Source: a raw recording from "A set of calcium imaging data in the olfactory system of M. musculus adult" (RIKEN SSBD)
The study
In vivo two-photon GCaMP imaging of sensory neuron cell bodies, their axon terminals in olfactory bulb glomeruli, and mitral/tufted cells, comparing activity under different nasal airflows (natural breathing, artificial sniffing, continuous flow) and during odors at several dilutions.

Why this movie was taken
It is one of many trials, here octylamine 1:100 with continuous airflow instead of sniff pulses; a companion trial uses one artificial sniff per 0.6 s. Odor, dilution and airflow are inferred from file labels, and the odor itself may be pulsed. The signal is from mitral/tufted cells in the olfactory bulb, inferred to be dendrites in glomeruli; GCaMP variant and genotype are not given. Both panels show the same 509 x 24 µm strip, 0.66 µm per pixel. Top: gray fluorescence, fixed contrast, lightly smoothed. Bottom: dF/F against the mean of 47-52 s, blurred 4 µm: black no change, red +30%, yellow +80%, white +150% or more, blue -25%, cyan -50%. 207 frames, 0.106 s apart, each the mean of 3 scans, cover 47.0-68.8 s of a 76 s recording. Odor times are not recorded; onset near 54 s is only an estimate from sampled trials of the series. No motion or bleaching correction; detector offset not subtracted.

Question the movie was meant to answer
Does mitral/tufted fluorescence change around the odor under continuous airflow, and if so when, where along the strip, and with what time course?

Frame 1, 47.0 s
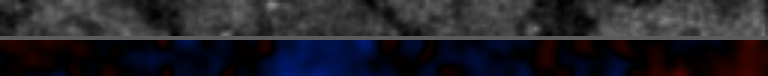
Mitral and tufted cells, the olfactory bulb's output neurons, are at rest before the estimated odor time, with only weak, patchy calcium fluctuations. Their apical dendrites probably form the brighter, mottled neuropil here. The dark gaps between patches may be vessels or unlabelled periglomerular cell bodies, so several glomeruli could lie along this half-millimetre strip.

In the bulb generally, sensory axons carrying one receptor type converge on a glomerulus and release glutamate onto these dendrites, while periglomerular and granule cells inhibit them. Calcium enters with spikes and synaptic drive, and GCaMP reports it with a lag. Sniffing normally packages this input into bursts, partly because many sensory neurons also respond to air pressure. Continuous airflow removes that rhythm, so the trial asks whether octylamine still drives, or suppresses, output neurons, and whether responses last or adapt.

Against the 47–52 s mean, which includes this moment, one region about 70 µm wide sits modestly low and the tissue at one end slightly high. Dendrites sharing a glomerulus could fluctuate together this way, through spontaneous input or ongoing inhibition, but a small focus shift or noise could look similar in one frame. Nothing yet resembles an odor response.

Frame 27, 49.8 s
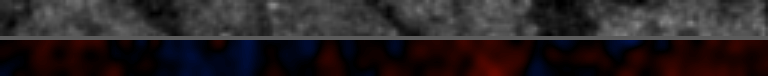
The output neurons are still at baseline, but their dendrites fluctuate in local groups rather than as one sheet. The region that was low at 47.0 s was above its mean 0.4 s later and dipped again near 48.0 s. It then rose about 10% at 48.9 s, together with the dendrites beyond the widest dark gap, while the tissue between them barely changed. The earlier dip was therefore brief, not ongoing inhibition.

These shifts tend to span about 60–100 µm and often stop at the dark gaps. That fits glomeruli, typically 50–100 µm wide in mice, whose mitral and tufted dendrites share sensory input and are electrically coupled, so they could rise and fall together. Neighbours moving in opposite directions argues against a laser-wide flicker, though noise and slight focus movement still contribute.

Averaged over a group, the changes stay within about 12% and mostly reverse in under a second. An odor response would have to be larger or longer-lasting than this.

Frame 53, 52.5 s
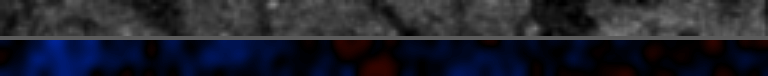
The output neurons remain at rest, and one glomerulus-sized group of dendrites makes the largest spontaneous swing so far. Lying between two dark gaps and about 75 µm wide, it rises to about +16% at 50.1 s, with the dendrites beyond the widest gap up about 8%. It is near its mean 0.1 s later, falls to 7–9% below it from 50.4 s, reaches −13% at 50.8 s and recovers by 51.1 s. Smaller dips follow at 51.3 and 51.6 s.

The rise and the dip both stop at the group's two borders, which supports a unit sharing input. A short burst of sensory drive followed by local inhibition or a lull would produce this order. GCaMP's slow decay would smooth very fast changes, so some of the frame-to-frame flicker is probably noise.

Now much of the strip is slightly low, most clearly in a patch about 50 µm wide near one end. That could be the start of shared inhibition, but a small focus or laser change could also lower many glomeruli together. The drop is absent at 52.1 s and no larger than earlier dips, so it is not yet evidence of an odor response.

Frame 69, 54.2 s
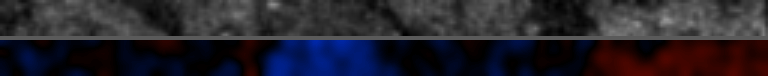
Neighbouring glomeruli again move in opposite directions, a contrast about as large as the swing near 50.1 s. In one, the mitral and tufted dendrites drop together to about 11% below their mean across about 75 µm. The drop stops at the dark gaps on both sides; it was barely present 0.3 s earlier and has deepened since. Beyond the widest gap, the dendrites are raised about 6% over more than 100 µm, as they briefly were at 53.7 s.

The glomerulus between these two rose by 6–9% at 53.0 s and was back at baseline by 53.5 s, so spontaneous shared activity here lasts about half a second. The widespread dip at 52.5 s had broken up by 52.8 s, which argues against shared inhibition starting then.

The new drop falls near the estimated odor onset and could be early inhibition by periglomerular cells, or reduced sensory drive. Similar dips reversed quickly before, so only persistence would make it an odor response. No strong excitation is visible yet.

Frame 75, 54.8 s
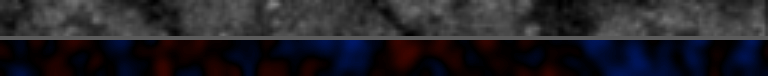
The dendrites in both glomeruli return toward baseline, so the opposing shifts at 54.2 s look like a brief spontaneous swing rather than the start of an odor response. The suppressed group stays low across its width until about 54.5 s, then mostly recovers within 0.1–0.2 s, leaving a weak dip beside one gap. Such a quick rise probably means that firing or synaptic input resumed once inhibition lifted or sensory drive returned.

Beyond the widest gap, the raised dendrites hold or rise slightly at 54.3 s, fade by 54.5 s, and are patchily just below their mean by 54.8 s. This fall probably reflects reduced firing followed by calcium clearance and GCaMP decay.

The two groups recover at nearly the same time but in opposite directions, which a common brightness change could not produce. Most of the strip is faintly low at 54.6 s, but that is gone a frame later, so it may be a small focus or laser change. No sustained excitation or inhibition is visible yet.

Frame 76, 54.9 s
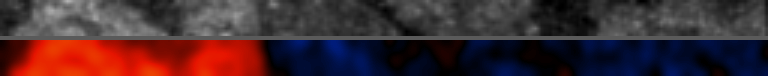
Mitral and tufted dendrites in what are probably two neighbouring glomeruli are suddenly excited, in the first change that looks like an odor response. Within one 0.1 s frame, GCaMP fluorescence goes from near baseline to roughly 25–35% above it across about 170 µm at one end of the strip. The rise is weaker over the dark gap between the two and ends abruptly at the far border of the second, where the adjoining dendrites stay slightly below their mean. The same mottled neuropil brightens in place, so a focus shift or laser flicker is unlikely.

Octylamine has probably activated the sensory axons feeding these glomeruli, whose glutamate, amplified by coupling among dendrites and external tufted cells, recruits the output neurons together. The abrupt start suggests synchronous input without a sniff pulse, though latency is unknown. The faint dip elsewhere could be lateral inhibition, but it is no larger than earlier fluctuations. Persistence is still untested.

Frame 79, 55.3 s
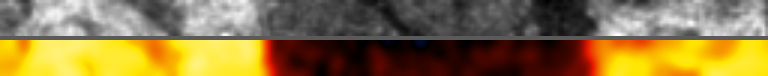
Octylamine now appears to recruit a second set of output neurons, about 0.2 s after the first. In the first two glomeruli, dendritic calcium climbs steeply to roughly +85–90% by 55.0 s, peaks near +100–107% at 55.1 s and has begun to slip by 55.3 s. Feedback inhibition and calcium removal probably already outweigh the sensory drive. Beyond the widest gap, over about 115 µm, the dendrites are still slightly low at 55.0 s, rise about 11% at 55.1 s, then jump to about +75% by 55.3 s.

Separate onsets argue against a shared imaging shift. The later group may receive receptors with lower odor affinity, which cross threshold later as concentration builds up, or early inhibition may delay its firing.

Between them, the dendrites beside the widest gap dip to 12–14% below rest at 55.1 s, over twice as deep as any pre-odor dip in that group, while those beside the second glomerulus stay within their earlier range. Early lateral inhibition or a brief loss of sensory drive in that one group is therefore plausible. Both sit slightly above baseline by 55.3 s; that could be weak excitation or stray light from bright neighbours.

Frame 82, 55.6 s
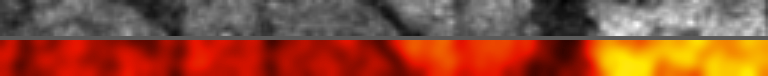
Output neurons in a third set of glomeruli are now recruited just as the first set falls nearly silent, so the response moves through the strip in staggered, brief bursts. Beside the widest gap, dendrites leap from near baseline to about +45% in one 0.1 s frame, edge up to +50%, then ease to roughly +35%. The group beyond that gap peaks near +100% at 55.4 s and is down to about +70% by 55.6 s. The first two glomeruli drop from about +95% to +20–25% within 0.3 s.

Both ends fired before the middle, so activity is not simply spreading to neighbours; different receptor thresholds or inhibition probably set each delay. Such a fast fall implies that firing nearly stopped, perhaps through feedback inhibition or a lapse in sensory drive.

Dendrites beside the second glomerulus climb to about +20% while it dims, which favours weak excitation over stray light.

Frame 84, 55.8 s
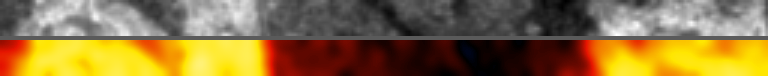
The first two glomeruli fire again, so their fall at 55.6 s was a pause between bursts. Their mitral and tufted dendrites climb from about +20–25% to +50–60% within one 0.1 s frame, then to roughly +90–95%, with the same sharp border as before. Beyond the widest gap, the dendrites ease to just under +60% and then turn up again, roughly 0.1 s behind.

The group between them does the opposite: dendrites beside the gap fall from about +35–40% to +15%, then almost to baseline. Their excitation thus fits within the first set's pause, and the two alternate. Lateral inhibition through periglomerular and short-axon cells could produce this, or each group may follow a shared input at its own phase.

The two onsets are about 0.7 s apart. Without sniff pulses, the repeat could come from intrinsic external tufted bursting, residual breathing-linked drive or a pulsed odor; one interval cannot establish a rhythm.

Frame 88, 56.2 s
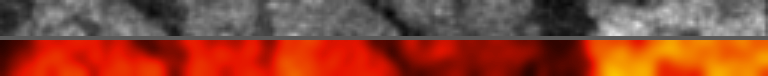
The response repeats with each group of output neurons keeping its place in the sequence, so a shared periodic drive now looks likelier than independent bursting. The first two glomeruli hold near +85–97% until 55.9 s. Beyond the widest gap, the dendrites reach roughly +110% at 55.9–56.0 s, slightly above their first burst. The middle dendrites then jump from about +10% to +30% within one frame at 56.0 s, while the first set falls to around +30% by 56.2 s.

The middle holds at least two units, divided by the oblique dark gap. Dendrites beside the widest gap peak near +32% and drop to about +20% by 56.2 s, while those next to the second glomerulus stay near +34%, probably with a later phase or longer input.

The middle rises while the far group is still high, so it is not simply released from inhibition by both neighbours. Peaks and middle onsets recur about 0.5–0.7 s apart, close to the companion trials' sniff interval of 0.6 s. In those trials most groups swing by about 20% with every sniff even before the odor; no such rhythm preceded this response, so a mislabelled trial is unlikely. Odor arriving in pulses within steady air would fit, but two cycles cannot settle it.

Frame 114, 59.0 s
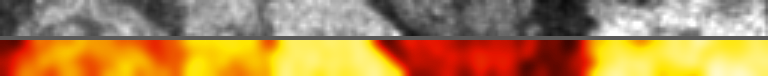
The output neurons keep a steady rhythm for the first 4 s of the odor response and divide into rhythmic and building types. Each rhythmic group bursts about once every 0.6 s: the first two glomeruli lead, the dendrites beyond the widest gap follow 0.1 s later, and those beside that gap about 0.25 s later. The order never changes, as expected if every burst answers a fresh pulse of drive. In other mice, mitral and tufted dendrites follow fluctuating odor concentration [PMC8127944], so pulsed octylamine within steady airflow is the likeliest source. Peaks in the first set sag from about +90% to +75–85%, a mild adaptation, while those beyond the gap hold near +105%.

Dendrites between the second glomerulus and the oblique gap climb from about +34% at 56.2 s to over +100% by 59.0 s, with only small dips. Neighbours drop from about +75–90% to +22% between 57.7 and 58.0 s, so slow GCaMP decay alone cannot explain the climb. In other mice, glutamate input to some glomeruli builds up over repeated sniffs [PMC8059884], so facilitating drive is a good candidate.

The dendrites beside the widest gap fall almost to rest whenever the first set peaks, then reach +35–50% as it falls. Their return to rest, without clearly dropping below it, fits a pause in drive as well as lateral inhibition. Beyond the gap, dendrites swing between about +30% and +110%, never resting.

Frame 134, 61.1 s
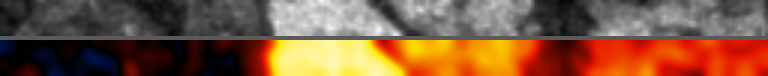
The building dendrites, between the second glomerulus and the oblique gap, reach their strongest response and then start to ease, while the first two glomeruli fall back to rest for the first time since onset. The building group climbs from about +105% to +134% by 60.8 s in steps about 0.6 s apart, peaking at 59.6, 60.2 and 60.8 s with shallow dips between, then slips to about +117% at 61.1 s. It therefore follows the same periodic drive as its neighbours, but each pulse adds to calcium that has not yet cleared, or to firing that does not stop.

The first set still cycles every 0.6 s, peaking near +70–80% and falling to about +20%. After its burst at 60.7 s it falls through that usual trough to baseline at 61.1 s. This probably reflects stronger inhibition or waning odor drive, but one trough cannot mark odor offset.

Dendrites beside the widest gap mostly oppose that set and reach about +65% at 61.0 s as it empties, their highest level yet. Release from lateral inhibition fits, yet both are raised at 60.8 s, so overlapping inputs at different phases also remain likely. Beyond the gap, dendrites drop to about +36%, still above rest.

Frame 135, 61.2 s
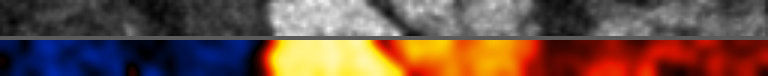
The output neurons of the first two glomeruli are pushed below rest, so 61.1 s caught them passing through baseline rather than settling there. Within one 0.1 s frame their dendrites drop to roughly 8% below the pre-odor mean across nearly the whole 170 µm, just when the next burst in their 0.6 s rhythm was due. Simple decay of the odor response would stop at rest, so tonic firing and its calcium have probably been cut, either by periglomerular and granule cell inhibition or by a lull in sensory drive. The dip is no deeper than some earlier ones but unusually broad.

The building group holds near +114%, stopping the dip sharply at the shared border. The dendrites beside the widest gap ease only to about +55%, whereas in earlier cycles they had lost roughly half their signal 0.2 s after a peak. A laser or focus change is therefore unlikely, and those two groups are probably still firing. Beyond the gap, dendrites slip from about +36% to +19%, their lowest since recruitment. Whether this is a deeper trough or waning input depends on a rebound.

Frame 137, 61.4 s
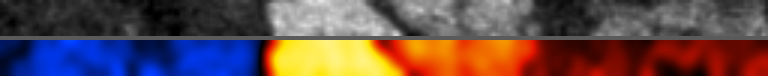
The output neurons of the first two glomeruli miss a burst and are driven further below rest, now deeper and broader than any pre-odor dip. Their dendrites go from about −8% to −15% and then −18% across most of the 170 µm, in shrinking steps, as expected if tonic firing has largely stopped and leftover calcium is clearing. In the 0.6 s rhythm they should be near a peak, so the pulsed drive has probably ended for them. Without detector-offset subtraction, the true fractional loss could be larger. Inhibition may be responsible, or the sensory axons may have gone quiet; in other mice, suppressed output dendrites usually showed reduced glutamate input too [PMC8059884].

Dendrites beyond the widest gap fall to about +12–14%, with no rebound. Those beside it ease only from about +55% to +47%, although in every earlier cycle they had plunged close to rest within about 0.4 s of a peak. That plunge came with each first-set burst, so its absence now fits release from lateral inhibition, or simply the end of pulsed drive. The building group stays near +103%, so its output neurons probably still fire. Odor offset near 61 s is likely but unproven.

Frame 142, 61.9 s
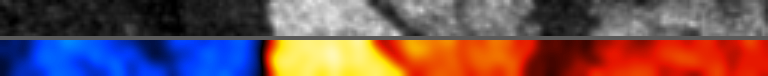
The output neurons beyond the widest gap begin to re-excite while those of the first two glomeruli stay silenced, so the two groups no longer cycle together. Dendrites beyond the gap stay near +15% until 61.5–61.6 s, then climb to about +31% across most of their width by 61.9 s. This ramp is slower than their earlier jumps, so firing is probably resuming weakly or less synchronously, without a new pulse behind it.

The first set edges down from −18% to about −25% and levels off, as expected once little tonic calcium is left to clear. It has now been below rest for about 0.7 s and has missed two bursts of its 0.6 s rhythm. Sustained local inhibition or quiet sensory axons would both explain this.

The building group holds near +105–110%, and the dendrites beside the gap near +45%. Neighbours lost calcium signal much faster than this, so these neurons are probably still firing, whether from continued odor or an after-response.

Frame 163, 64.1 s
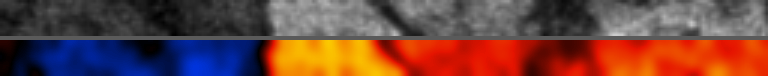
The output neurons have left their burst rhythm and now change slowly, each group in its own direction, so a long after-response looks likelier than continued octylamine drive. No group jumps by more than ordinary baseline flicker, although several bursts would have been due.

The first two glomeruli stay silenced, then from about 62.7 s creep from −25% to −10–15%, reaching baseline only at their outer edge. Such gradual recovery probably reflects tonic firing returning as inhibition wanes or sensory axons recover. In other mice, glomeruli excited by an odor are often suppressed after it ends, while others become active [PMC13066794].

The building group declines from about +105% to +65%. Calcium signal fell by more than this within 0.3 s elsewhere, so firing is probably fading, not stopped. The dendrites beside the widest gap ease to about +30%, while those beyond it rise to just over +40% by 62.5 s, then hold near +40%. These opposite trends argue against bleaching or drift. Lingering odor or persistent network activity could sustain the firing; odor offset, perhaps near 61 s, remains unconfirmed.

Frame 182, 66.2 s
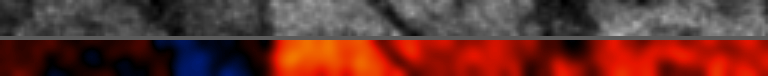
The output neurons are drifting back toward rest from both sides, and the first two glomeruli, which had acted as one set, now recover separately. Dendrites in the outer glomerulus stay about 5–7% below rest until 64.8 s, reach baseline by 65.2–65.5 s and are about 3–6% above it from 65.8 s. The second still averages about −5%, and near −8% on the side facing the first, so its tonic firing is probably returning later, perhaps because local inhibition lasts longer or its sensory axons recover more slowly.

The building group holds near +60–65% until 64.9 s, then falls to about +35% by 65.8 s, with a brief rise to about +45% since. That fall coincides with the outer glomerulus's recovery, so weakening lateral inhibition is possible. Yet the two were active together during the odor response, so both may simply be losing its after-effects.

Dendrites on both sides of the widest gap ease to about +22–26%. This after-response is therefore fading group by group, without renewed bursts.

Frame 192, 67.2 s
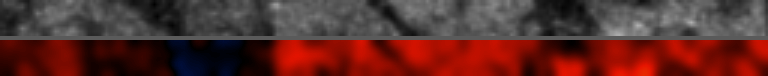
The building group's output neurons lose more of their after-response and come level with their neighbours. Their dendrites fall from about +43% to +24% between 66.2 and 66.7 s, then hold near there. They now match the dendrites across the oblique gap, which stay near +20–25% despite flicker, so the extra activity that set this group apart has largely gone. Fading sensory drive or waning recurrent excitation would both fit; a level still above rest suggests some firing continues.

The second glomerulus rises from about −5% to near baseline by 66.5 s, but much of it dips just below rest again at 67.2 s, so its recovery from suppression remains incomplete. The outer glomerulus stays mildly raised, at 5–15%, probably a small rebound or ordinary spontaneous activity. Beyond the widest gap, dendrites ease only slightly, to about +20%. The groups are converging, but the strip has not fully returned to its pre-odor state.

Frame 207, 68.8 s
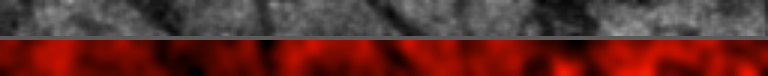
The output neurons converge on a similar, mildly raised calcium level, so the response now survives mainly as a faint after-effect. The second glomerulus loses its last clear suppression: parts sit below rest until 67.5 s, then most of its dendrites hover between baseline and about +10%, probably because tonic firing has resumed. The building group stays near +20–25% until 68.0 s, dips to about +8–12% at 68.3–68.6 s, and is near +17% at 68.8 s. Its rebound is no larger than ordinary fluctuation and comes with a slight rise in most of the strip, so a new burst is not established.

Dendrites beyond the widest gap remain near +20%. With nearly every group 10–20% above rest, lingering activity is plausible, but the widest dark gap is also about 12% up, so out-of-focus light or slow drift could contribute. In this trial, continuous airflow did not prevent strong, group-specific excitation and later suppression. The rhythm stopped with the excitation, which suggests pulsed odor drive ending near 61 s, though no record of the odor confirms it.

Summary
Sensory axons sharing a receptor type excite mitral and tufted dendrites within a glomerulus, while local interneurons inhibit them; GCaMP reports the resulting calcium with a lag. From 47.0 to 54.8 s, glomerulus-sized groups showed only brief fluctuations, at most about 16%. At 54.9 s two neighbouring glomeruli, about 170 µm together, rose 25–35% in one 0.1 s frame. The group beyond the widest gap followed at about 55.1–55.3 s, and those between by about 55.4–55.6 s. The rhythmic groups then burst ten times, every 0.6 s and always in the same order, until about 61 s. The first two cycled between roughly +20% and +100%, their peaks sagging to +70–80%; dendrites beside the widest gap peaked about 0.25 s later, as these fell. A building group next to the second glomerulus climbed to about +134% by 60.8 s. At 61.2 s the first two glomeruli fell below rest, reaching about −25% by 61.9 s, as the building group held above +100%. Rhythmic bursting gave way to slow, group-specific drift. By 68.8 s most dendrites were 10–20% above rest, probably a fading after-effect mixed with some out-of-focus light or drift.

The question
Yes. Output-neuron fluorescence clearly changes under continuous airflow: it is near baseline at 47.0 s, rises abruptly at one end of the strip at 54.9 s, and is raised in nearly all groups at 56.2 s. Place and time course differ by group: repeated bursts in the first two glomeruli, then suppression; a slow, stepped build and decline next to them; later-phase bursts beside the widest gap; bursts above rest beyond it. The frame at 61.9 s shows suppression and strong excitation side by side, which a common imaging shift could not produce. A second continuous-airflow trial of the same strip repeats the sequence, so it is not a chance event. Without odor times or a blank, latency, exact odor offset and octylamine specificity remain unknown, and glomerular identity is inferred. Airflow comes only from file labels, but the absence of any 0.6 s rhythm before the odor agrees with them.

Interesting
1. Rhythm without sniff pulses. Bursts recurred every 0.60 s, with group-specific phases, only from onset to about 61 s. This matches the sniff interval of the periodic-airflow trials, whose rhythm also ran before and after the odor. Pulsed odor delivery in steady air is the likeliest drive; intrinsic external tufted bursting at exactly that interval is less likely. I am confident of the rhythm, but its source is inferred. Recording nasal pressure and odor concentration, then imaging sensory terminals, would settle it.

2. Suppression beside persistent excitation. The first two glomeruli stayed below rest from 61.2 s, one until about 65.3 s and the other until about 66.5 s, while the building group stayed high. In other mice, glomeruli excited by an odor can be suppressed after it ends [PMC13066794], and odor-evoked suppression usually comes with reduced glutamate input [PMC8059884]; strong lateral inhibition was scarce in another study [PMC6367436]. The suppression is clear, its cause uncertain. Dual-colour imaging of axons and dendrites, with local GABA receptor block, would test it.

3. Building instead of adapting. One group climbed in steps for about 6 s and took several more to decline. In a periodic-airflow trial the same group passed +110% within its first burst, so steady airflow seems to slow its recruitment. Facilitating glutamate input, as seen in some glomeruli of other mice [PMC8059884], recurrent excitation or slow calcium clearance could contribute. I am confident of the time course, less of continued firing. Electrical recording with timed odor pulses of different lengths would tell.

